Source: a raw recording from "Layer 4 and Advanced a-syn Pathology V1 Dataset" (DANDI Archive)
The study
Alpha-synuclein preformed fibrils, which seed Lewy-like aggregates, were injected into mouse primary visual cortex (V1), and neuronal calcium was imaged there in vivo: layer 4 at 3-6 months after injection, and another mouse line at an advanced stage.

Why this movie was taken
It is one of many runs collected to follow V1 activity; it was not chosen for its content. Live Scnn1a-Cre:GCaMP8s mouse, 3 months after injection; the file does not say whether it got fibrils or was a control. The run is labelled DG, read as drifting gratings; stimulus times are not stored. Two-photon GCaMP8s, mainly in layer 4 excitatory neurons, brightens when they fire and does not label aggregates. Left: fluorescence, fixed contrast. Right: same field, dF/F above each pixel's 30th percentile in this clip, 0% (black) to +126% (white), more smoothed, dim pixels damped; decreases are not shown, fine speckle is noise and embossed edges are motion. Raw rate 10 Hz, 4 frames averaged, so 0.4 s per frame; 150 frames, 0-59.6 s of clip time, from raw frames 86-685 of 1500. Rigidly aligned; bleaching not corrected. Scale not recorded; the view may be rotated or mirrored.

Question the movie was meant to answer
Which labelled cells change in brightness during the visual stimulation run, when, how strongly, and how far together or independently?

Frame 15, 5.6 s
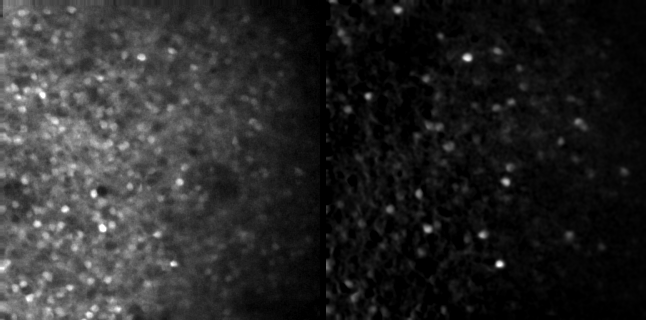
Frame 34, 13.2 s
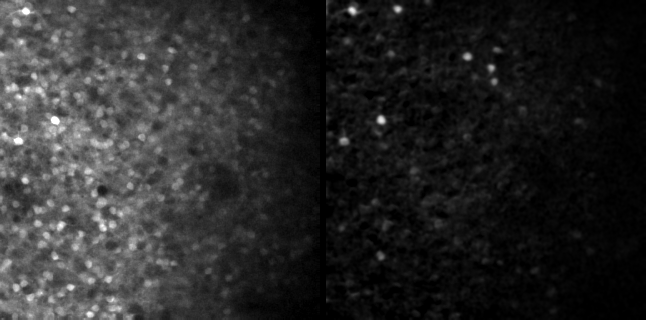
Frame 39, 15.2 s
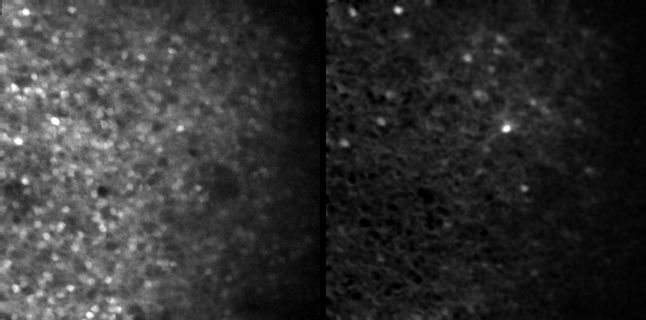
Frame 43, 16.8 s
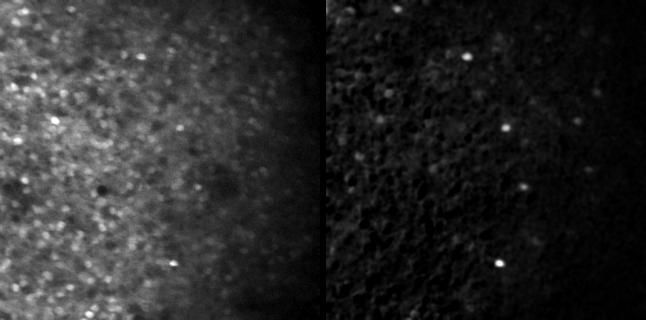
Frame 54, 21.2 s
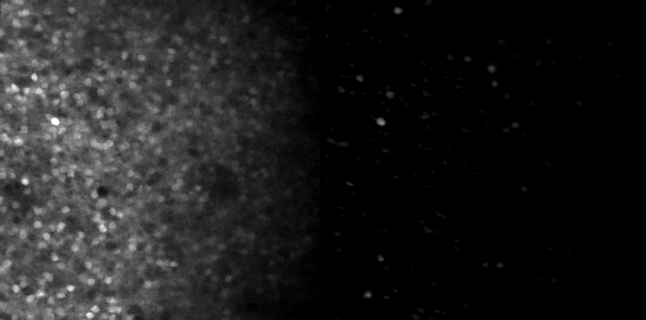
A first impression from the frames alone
Two layer 4 somata are active mainly during the two tissue-movement epochs. Matching positions across the contact sheets, the upper-margin soma is raised in nearly every sampled frame from 5.6 s to about 21 s, nearly lost at 22.0 s, indistinct from 23.6 to 29.6 s, and back from 30.8 to at least 35.6 s. The upper-field soma is bright at 5.6, 13.2, 16.8 and 18.4 s, fades by 22 s, and returns at 31.2-34.0 s. These windows largely coincide with the epochs of tissue movement (about 4-21 and 30-39 s). The notes treat each appearance separately. Movement and arousal are known to modulate V1 cells, so these may be state-coupled neurons holding raised firing across several 4 s cycles. The alternative is that brain displacement moves these somata into the focal plane.

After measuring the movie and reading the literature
Two visual cortex cells active while tissue moves
In this one-minute recording from one mouse's visual cortex, two of 370 outlined nerve cells brighten in both of the two periods when the tissue is moving and are mostly quiet otherwise; this is probably real activity of a well-known, behaviour-linked kind, although focus shift and chance could not be fully tested.

What cannot be tested comes first: this excerpt has no depth stack, running, pupil or stimulus record, and holds two movement bouts. It can show whether two cells brighten in both, but only suggest why.

They do. The tissue moves at about 3-22 s and 30-38 s. The upper-margin soma, A, is near its surround until 5 s, roughly doubles within a second, stays level to 18 s, is almost gone by 22 s and returns at 30.8 s. The second soma, B, dips at 11 s, peaks at 16.4 s and returns for two to three seconds near 31 s. So 2 of 2 named cells rise in 2 of 2 bouts, as do 5 of 370 segmented cells by a 0.2 dF/F criterion; 9 of 14 risers of the first bout do not reach it in the second.

How special they are depends on the measure. With residual tile motion they rank first and second of 370 (0.84, 0.83), above the best-of-370 time-shift null. With the size or speed of the alignment correction, B stays first but A drops to rank 4-10, inside the null. A also rises at 55.6 s without movement, and a small movement at 58.4 s drew no response.

Firing is better supported than focus. At matched lateral position A and B are bright in movement and dark in quiet, though only three moving frames match. A's plateau barely follows displacement, one depth variable cannot yield both traces, and 23 of 24 neighbours of A change little. Against this, local texture and footprints change slightly in movement, so a minor optical contribution is likely. The display cannot have produced the effect: traces are from the fluorescence panel, unsaturated, and unchanged without my extra registration. A short excerpt with two bouts can exaggerate coincidence.

Coupling to running or arousal is inferred. The cells cannot be followed in this mouse's other runs; similar cells exceed the null in 2 of 5 other movies and not in 3. I claim nothing about layer 4 in general or about synuclein, as treatment is unknown.

The nearest opened paper, PMC5030095, already reports locomotion-responsive layer 4 excitatory cells during gratings; PMC5289925 gives single-cell coefficients up to 0.81; PMC7318612 documents axial artefacts, chiefly for boutons. No paper of this study was found. Nothing new remains beyond two further examples, one with a plateau-like time course.

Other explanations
Axial displacement as the main cause: about 7%. For: tracks movement, similar plateau height in both epochs of A, slight texture change, axial shifts of several microns during running documented (PMC7318612). Against: items 1-6 of the explanation; in epoch 1 14 of 370 somata rise but only 3 fall by more than 0.2, where a focus shift should also darken cells. Not directly testable here.

Neuropil or field-wide brightening: under 2%. Ring neuropil does correlate (A 0.43, B 0.55), but the partial correlation with motion after removing it and the population mean is 0.63 and 0.64, and ranks hold for neuropil weights 0, 0.7 and 1.0.

Real activity, but visually driven or coincidental: about 15%. For: 2 epochs only; A inside the null for 1 of the 2 kinds of motion measure; 15 motion-correlated cells is within the null's 95% of 35; the 55.6 s transient without movement. Against: 2 of 2 epochs; little power of A and B in the field's 3.96 s rhythm (0.06, 0.14 vs 0.32), which is only presumed to be the stimulus cycle.

Synuclein-related hyperactivity: about 1%, untestable (treatment unknown).

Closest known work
Nearest, PMC5030095 (opened, passages): Pakan et al. 2016, mouse V1 layers 2/3 and 4, running mice, gratings. 47% of layer 2/3 excitatory cells locomotion responsive; 331 layer 4 excitatory cells not significantly different. Same: layer 4 excitatory cells, gratings, state coupling. Differs: running measured, GCaMP6f, no fibrils. Left as new: nothing beyond two further examples with a movement proxy, one having a flat plateau.

PMC5289925 (opened, passages): most putative excitatory V1 cells correlate with locomotion, significant coefficients -0.30 to 0.81, degree stable over 14 days. Differs: running measured, many cells.

PMC7318612 (opened, passages): axial motion in running mice gives false changes in V1 synaptic boutons. Supports the rival; its main concern is boutons under 1 micron, not somata.

PMC8643497 (opened, passages): fibril-seeded mice, layer 2/3 somatosensory cortex, higher activity in still and whisking epochs. Differs in area, layer and group comparison.

PMC11281783 (not opened, opening lines only): cholinergic axons carry a binary locomotion-state signal in visual cortex; a lead only.

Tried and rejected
Following the cells into the two other runs of mouse 1305: different fields. Population recruitment by movement: 15 cells with r>0.6 lies within the null. Whole-field image correlation as a depth index: confounded by activity, replaced by local texture with a synthetic control, which is not a true depth control. A fixed lag of A behind B: dropped, because A leads in epoch 2. A's rank 1 as a general result: dropped, because it depends on the motion measure.

Processing checks: traces come from the fluorescence panel, not the dF/F panel, so the 30th-percentile baseline and black clipping cannot have made them; no pixel of either soma saturates; ranks are the same with and without my residual registration. Four-frame averaging and rigid alignment can blur and can limit timing to 0.4 s but not double one soma for 12 s. The 60 s excerpt can inflate a two-epoch coincidence, and the first reader selected these cells from the field. Checks failed on library versions.

